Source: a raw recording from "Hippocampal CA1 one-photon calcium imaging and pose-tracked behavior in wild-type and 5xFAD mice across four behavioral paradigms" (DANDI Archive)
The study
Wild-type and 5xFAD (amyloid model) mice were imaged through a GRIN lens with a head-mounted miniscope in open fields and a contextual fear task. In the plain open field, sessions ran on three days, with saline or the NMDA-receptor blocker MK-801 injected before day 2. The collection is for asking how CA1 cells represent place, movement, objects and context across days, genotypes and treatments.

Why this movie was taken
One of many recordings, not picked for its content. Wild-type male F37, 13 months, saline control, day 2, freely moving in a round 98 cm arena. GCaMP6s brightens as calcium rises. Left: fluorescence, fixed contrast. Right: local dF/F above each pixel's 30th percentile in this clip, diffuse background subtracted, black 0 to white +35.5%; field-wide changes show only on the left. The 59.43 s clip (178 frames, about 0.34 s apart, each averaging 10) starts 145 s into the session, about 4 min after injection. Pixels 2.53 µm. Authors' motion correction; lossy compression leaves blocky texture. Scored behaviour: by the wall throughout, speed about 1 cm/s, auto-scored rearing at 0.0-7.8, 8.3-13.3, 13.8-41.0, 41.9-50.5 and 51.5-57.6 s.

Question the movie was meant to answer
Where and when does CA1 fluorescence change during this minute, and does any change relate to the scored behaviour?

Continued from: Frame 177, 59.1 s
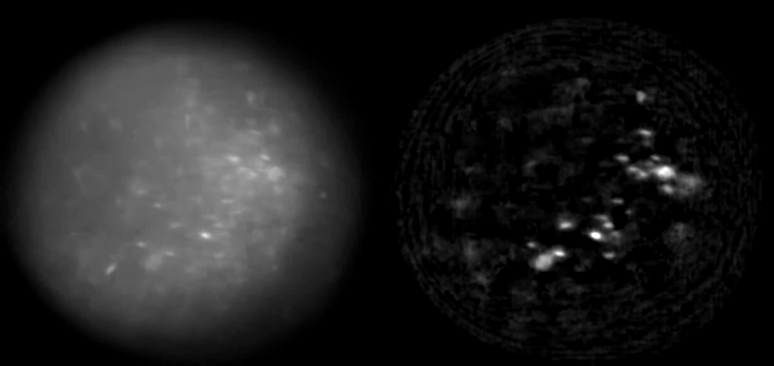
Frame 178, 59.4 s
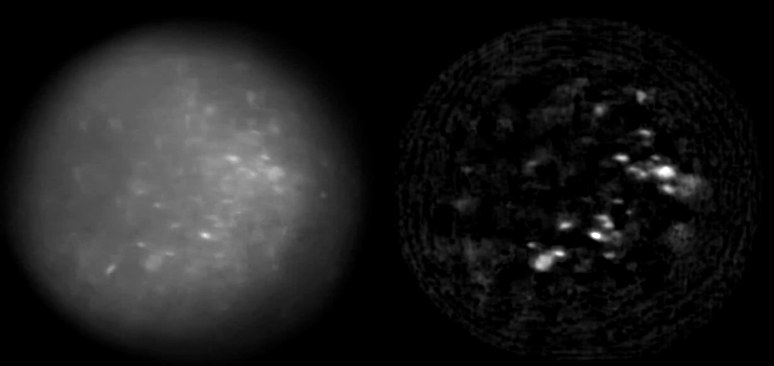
One more cell high in the sheet probably begins loading calcium as the clip ends. Its rounded spot goes from barely visible to clear within a single 0.34 s sample, with a faint match in raw fluorescence, at the site of an upper cell that fired near 31 s. That speed fits a fresh burst in the same cell, although no later frame can confirm it. Closer to the active group on the brighter side, the recurring elongated source on its field-centre flank strengthens, and the small spot below the bright body gains too. The distant lobe barely changes. The persistent lower cell and the broad low source stay loaded, either from continued spiking or because GCaMP6s decays too slowly to show a change.

These gains are again separate and in place, with no front, and the field-wide brightening levels off at a high point. They come almost 2 s after scored rearing ended, too late to tie closely to that transition. Over this minute, local cell turnover is well supported and its onsets do not follow scored rearing; only the field-wide rises tend to fall around its scored ends, for reasons the movie cannot settle.

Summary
CA1 pyramidal cells admit calcium when they spike, and GCaMP6s reports each burst with a fast rise and slow decay; isolated cells here lose half their signal in about 4 s. At 0.0 s the sheet held two states: sparse active cells, and a patch about 170 by 110 µm near one edge, above the top of the scale. The patch only recovered. It split into soma-sized bodies, shrank to a two-lobed core by 7-10 s and was a faint remnant by 25.9 s. Meanwhile scattered cells fired in turn: mid-field cells (2-13 s), a group above the former patch (16-22 s), then mid-field again (22-26 s). Many sites fired more than once, and some cells rose together repeatedly. One lower cell loaded by 25.9 s, faded and refired near 32, 38, 46, 50 and 55 s. A low row activated at 44.7-46.7 s, partly at sites lit near 37 s, and a group on the brighter side passed activity from one soma to an adjacent body (46.7-56.7 s). Raw fluorescence also rose across the whole field: slightly near 8 s, by 5-7% near 41-44 s, by about 11% from 49.7 s to a peak near 52.4 s, and again from 57.8 s to the end. No clear travelling front appeared.

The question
The movie answers where and when clearly, and the behavioural part only partly. Local change is concentrated in the edge patch (0.0 and 7.1 s, nearly gone by 25.9 s), and then in small groups in mid-field, low in the sheet and on the brighter side (25.9, 50.4 and 59.4 s). Onsets of individual sources are no more frequent around the ends of scored rearing than elsewhere. Field-wide fluorescence differs: it rose around four of the five scored ends (7.8, 41.0, 50.5 and 57.6 s, but not 13.3 s), more than when the same end times were shifted through the clip. The rises near 41.0 and 50.5 s began before rearing ended, so the scored break did not cause them. Neuropil activity, blood volume, focus or head movement could all contribute, and similar broad rises occur in a control mouse with no scored rearing. Rearing is scored for about 55 of 59 s, with brief gaps, and the comparison was made after seeing the data, so this is a lead rather than a demonstrated link.

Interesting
1. The patch is probably the tail of a local calcium microwave, as reported after synapsin-driven viral GCaMP expression (200-300 µm wide, 5-25 µm/s; PMC11265795); that study did not test the CAG promoter used here. Its decay matches single cells, so no continued firing is needed. In a clip of this mouse from the day before, a patch arose at the same site and slid about 200 µm in 13 s (15 µm/s); clips from three other mice showed none. Confidence is fairly high for recurrence, moderate for a microwave; a focal discharge is not excluded. Examine the seconds before the clip and the whole sessions, record local field potential, check expression by histology, and mask such events before analysing place or genotype.

2. Some cells rose together repeatedly: two mid-field cells near 7, 13 and 25 s, and close-set spots beside the lower cell near 41 s and again from 54 s. This could mean shared input or tuning, or, for the close spots, processes of one cell. Confidence is moderate for recurrence, low for cause. Extract demixed traces, test coincidences against time-shifted data, and compare position and head direction over the session.

3. Near 51-56 s, activity shifted from the distant lobe to the body beside the active soma. Overlapping sources firing in turn seems likelier than a slow wave, with low to moderate confidence. The group lies roughly 50 µm from where the previous day's patch began among discrete bright spots, so the seconds after this clip are worth checking for another wave. Unaveraged frames and two-photon imaging could separate somata from processes and measure any delay.

